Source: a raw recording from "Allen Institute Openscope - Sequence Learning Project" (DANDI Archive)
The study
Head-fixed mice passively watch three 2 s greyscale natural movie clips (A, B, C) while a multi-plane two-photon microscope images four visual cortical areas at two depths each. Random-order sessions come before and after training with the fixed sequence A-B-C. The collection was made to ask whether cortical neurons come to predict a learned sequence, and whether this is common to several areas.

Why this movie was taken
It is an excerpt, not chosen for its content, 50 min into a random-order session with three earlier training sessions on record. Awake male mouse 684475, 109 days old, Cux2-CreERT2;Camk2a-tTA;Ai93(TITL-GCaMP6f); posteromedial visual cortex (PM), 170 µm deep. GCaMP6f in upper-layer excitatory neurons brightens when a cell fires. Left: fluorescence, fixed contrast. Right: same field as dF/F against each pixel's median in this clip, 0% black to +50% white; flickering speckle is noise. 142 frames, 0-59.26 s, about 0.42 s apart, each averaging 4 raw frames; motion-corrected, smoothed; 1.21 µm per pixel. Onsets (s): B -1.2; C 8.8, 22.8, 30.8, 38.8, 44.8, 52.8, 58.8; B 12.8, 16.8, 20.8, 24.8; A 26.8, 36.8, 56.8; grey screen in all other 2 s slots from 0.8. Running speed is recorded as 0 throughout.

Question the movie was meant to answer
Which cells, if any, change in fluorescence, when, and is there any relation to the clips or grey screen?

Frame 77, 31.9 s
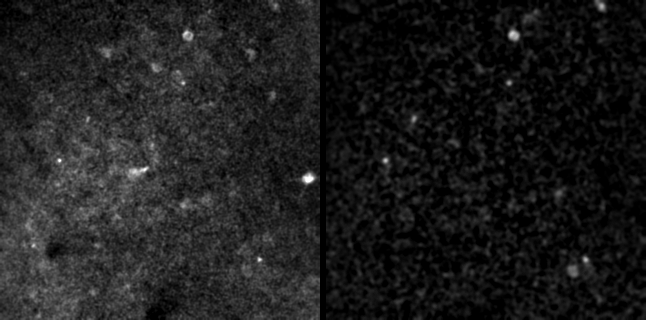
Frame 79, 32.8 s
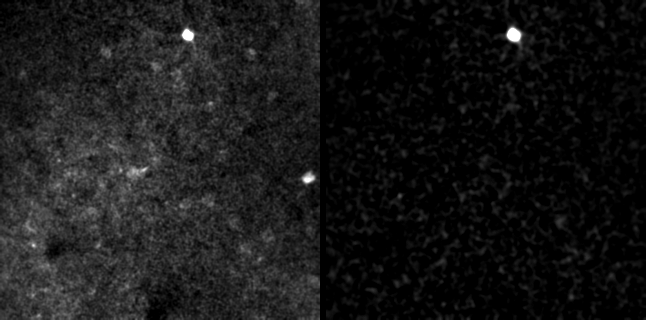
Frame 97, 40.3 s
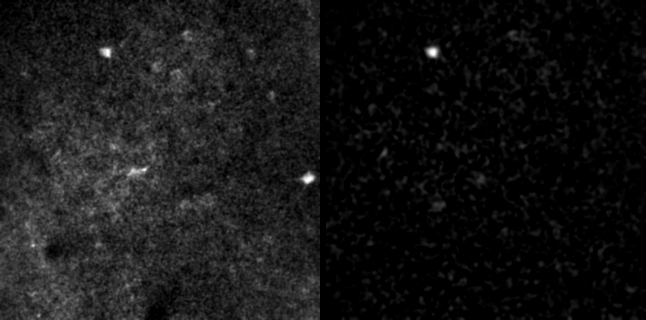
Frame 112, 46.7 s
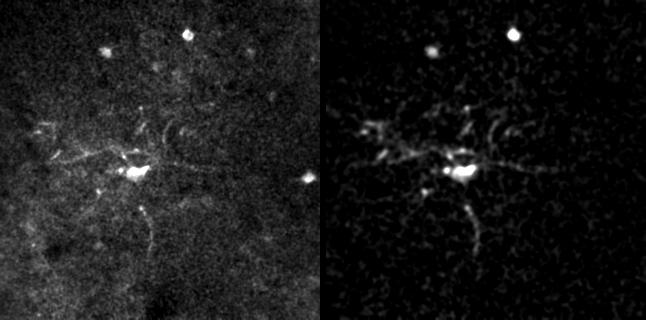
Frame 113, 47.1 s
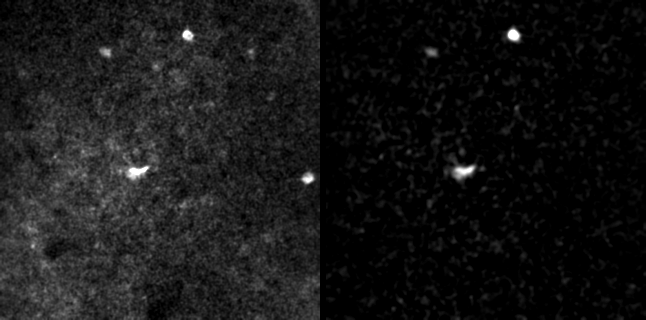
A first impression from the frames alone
Two neurons acquire an early-C response within a minute, each joining at a different C. Seen: the lower edge soma fires in the first 0.6 s of C from the third C (30.8 s). The upper neuron joins only at the fourth C (38.8 s), abruptly, saturating with its dendrites in its first strong response, and then fires 0.5-0.7 s into every later C. The late-C neuron fired in all six complete Cs. Inference: one global rise in gain should recruit both early cells together and also change the late-C cell, so staggered, all-at-once onset looks more like cell-specific recruitment. In hippocampus, a single dendritic plateau can create a stimulus-locked response in one trial, and the first dendrite-filling burst at 39.5 s invites that comparison. Gaze, arousal or slow drift in responsiveness remain likely alternatives. The upper neuron had fired once before, early in B (17.2 s), so it was not simply silent or out of focus.

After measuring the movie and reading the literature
Two neurons strengthen their response to one clip
Within one minute, 2 brain cells went from weak or absent to strong responses to the start of one movie clip, but one grew gradually and the other had probably answered the clip faintly at its first showing and also fired to other clips, so this looks more like ordinary drift in responsiveness than sudden learning.

What could not be tested comes first: the movie has no pupil, gaze or whole-session trial series, so cause and persistence are unknown.

Two of the PM neurons in this clip become stronger responders to the start of clip C. That is in the pixels, and is neither focus nor motion, nor sampling phase, which matches across the trials compared.

The account of staggered, all-at-once recruitment does not hold for both. The display clips bright somata, so I ranked trials on unclipped fringe pixels. The edge cell climbs through 7 of 7 Cs (5, 41, 201, 387, 398, 547, 569), and a line fits better than a step with or without the truncated last C. Joining at the third C is where a ramp becomes visible. The upper cell is step-like (42, 1, 18, 351, 474, 240, 527), which counts against a pure drift reading. But at 1 of its 3 earlier Cs it gave a weak soma-shaped event at the same phase, the largest of 97 quiet frames. This is one event; a spontaneous one would land in that window about 7% of the time.

Nor is it an early-C neuron only. It fired in 1 of 4 Bs and, unmentioned in the finding, strongly in 1 of 3 As, just before the last C.

The argument against shared gain used the late-C cell's constancy. That is clipping: its fringe varies about twofold. Overall event rate also rises in the clip. Yet late-C variation follows neither early cell (r=-0.27 and 0.01), their mutual r=0.83 falls to 0.14 without the trend, and another C cell fades. Fluctuation partly private and partly shared fits best.

The plateau comparison has little support: dendrites light up in 5 of 5 strong bursts, one of them during A, and the response did not move earlier, unlike hippocampal odour fields (PMC13247236); sampling limits this.

In 5 other movies, 4 of 47 variable cells join late and 3 of 47 drop out early; responses cluster in time (137 switches against 181 expected). The only other movie of this mouse has neither. Late blocks exceed shuffles (p=0.018), early blocks less clearly (p=0.09), and this clip has 2 late and 0 early (0.27 expected, p=0.03, post hoc). So a mild bias to joining is not excluded.

The nearest opened paper, PMC8397750, reports movie-locked episodes with variable gain in V1; PMC9481246 ties such variation to pupil. No source paper was found. What remains new is a two-cell example in PM. Seen: amplitude change, probable precursor, non-specific firing. Inferred: slow responsiveness drift. A one-minute excerpt can make such drift look like acquisition.

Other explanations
Contributors overlap, so the figures do not sum to 100%.
1. Single-event, plateau-like induction of the upper cell at C4 (about 4%). FOR: step-like with and without C7; first strong burst fills dendrites. AGAINST: probable weak same-phase event at C1; dendrites fill in 5 of 5 strong bursts, one during A; no earlier shift afterwards (0.24 dF/F at C4+0.3 s, then 0.07 and 0.04 at +0.2 s), though 0.42 s sampling limits this; A response also appears; cannot explain the ramping edge cell.
2. Shared gain or arousal rise (about 35% as contributor). FOR: the 2 cells covary (r=0.83; 0.76 without C7); event onsets per 10 s rise from 17 and 25 to 27-35; A cells are largest at the second or third of 3 As; the constant late-C cell was a clipping effect. AGAINST: once the trend is removed r=0.14; late-C fringe follows neither cell (r=-0.27 and 0.01); cell x184,y203 fades.
3. Gaze change (about 15% as contributor): untestable here; no data.
4. Focus or registration drift (about 3%): shifts <=0.05 px and constant sharpness.
5. Sequence context (about 5%): grey precedes weak (C1, C3) and strong (C5, C6) trials alike.
6. Post hoc choice of 2 cells: certainly contributes; p values above are uncorrected for this.

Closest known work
Nearest: PMC8397750 (passages opened): mouse V1 L2/3 GCaMP6s, repeated natural movies. Same: brief movie-locked episodes, largely stochastic variation across trials within a session, episode gain varying while timing is stable. Differs: V1, 30 repeats, gain change emphasised across weeks. Left as new: only a two-cell example in PM over one minute.
PMC9481246 (passages opened): similarity of movie responses depends on pupil change, within and between blocks. Differs: Neuropixels, population measure, pupil recorded.
PMC8397766 (passages opened): movie responses drift over weeks; pupil correlates with single-trial gain (r=0.31 for movies). Differs: sessions, not minutes.
PMC13247236 (passages opened): CA1 events above 10 sd precede new odour fields in about 8-15% of cases, fields about 0.42 s earlier than the event. Same: response appearing after a large event. Differs: hippocampus, holographic test, earlier shift not seen here.
PMC9020820, PMC10956720: search hits, not opened. Searches for abrupt single-event formation of visual cortical responses gave no neocortical demonstration; titles and abstracts only.

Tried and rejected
Focus or motion drift: none. Clipping: soma ROIs saturate, so unclipped fringe pixels rank trials. Averaging: 4 raw frames per frame blur brief events, but first samples after onset are at the same phase for C2-C4 (0.29-0.32 s) and for C5-C6 (0.16-0.17 s), and C1 matches C7 (0.03-0.04, 0.45-0.46 s), so the rise is not aliasing. The dF/F median is taken over this clip; traces here come from the left panel. Excerpting: a one-minute window cannot tell a lasting change from one on/off episode, and alone could make a fluctuation look like acquisition. Positive control: the template finds visible frames 42 and 75 (robust z 27.9, 14.2). Equivocal: edge cell at C2 (2.6 and 2.3 sd; spatial z about 0 then 3.8 in frames 55-56). Edge soma lies within 12 px of the border, so its annulus is one-sided. My earlier count of 56 cell-clip pairs with 4 early blocks counted some cells twice; by ROI it is 47 and 3, and processes of one cell may still be split.

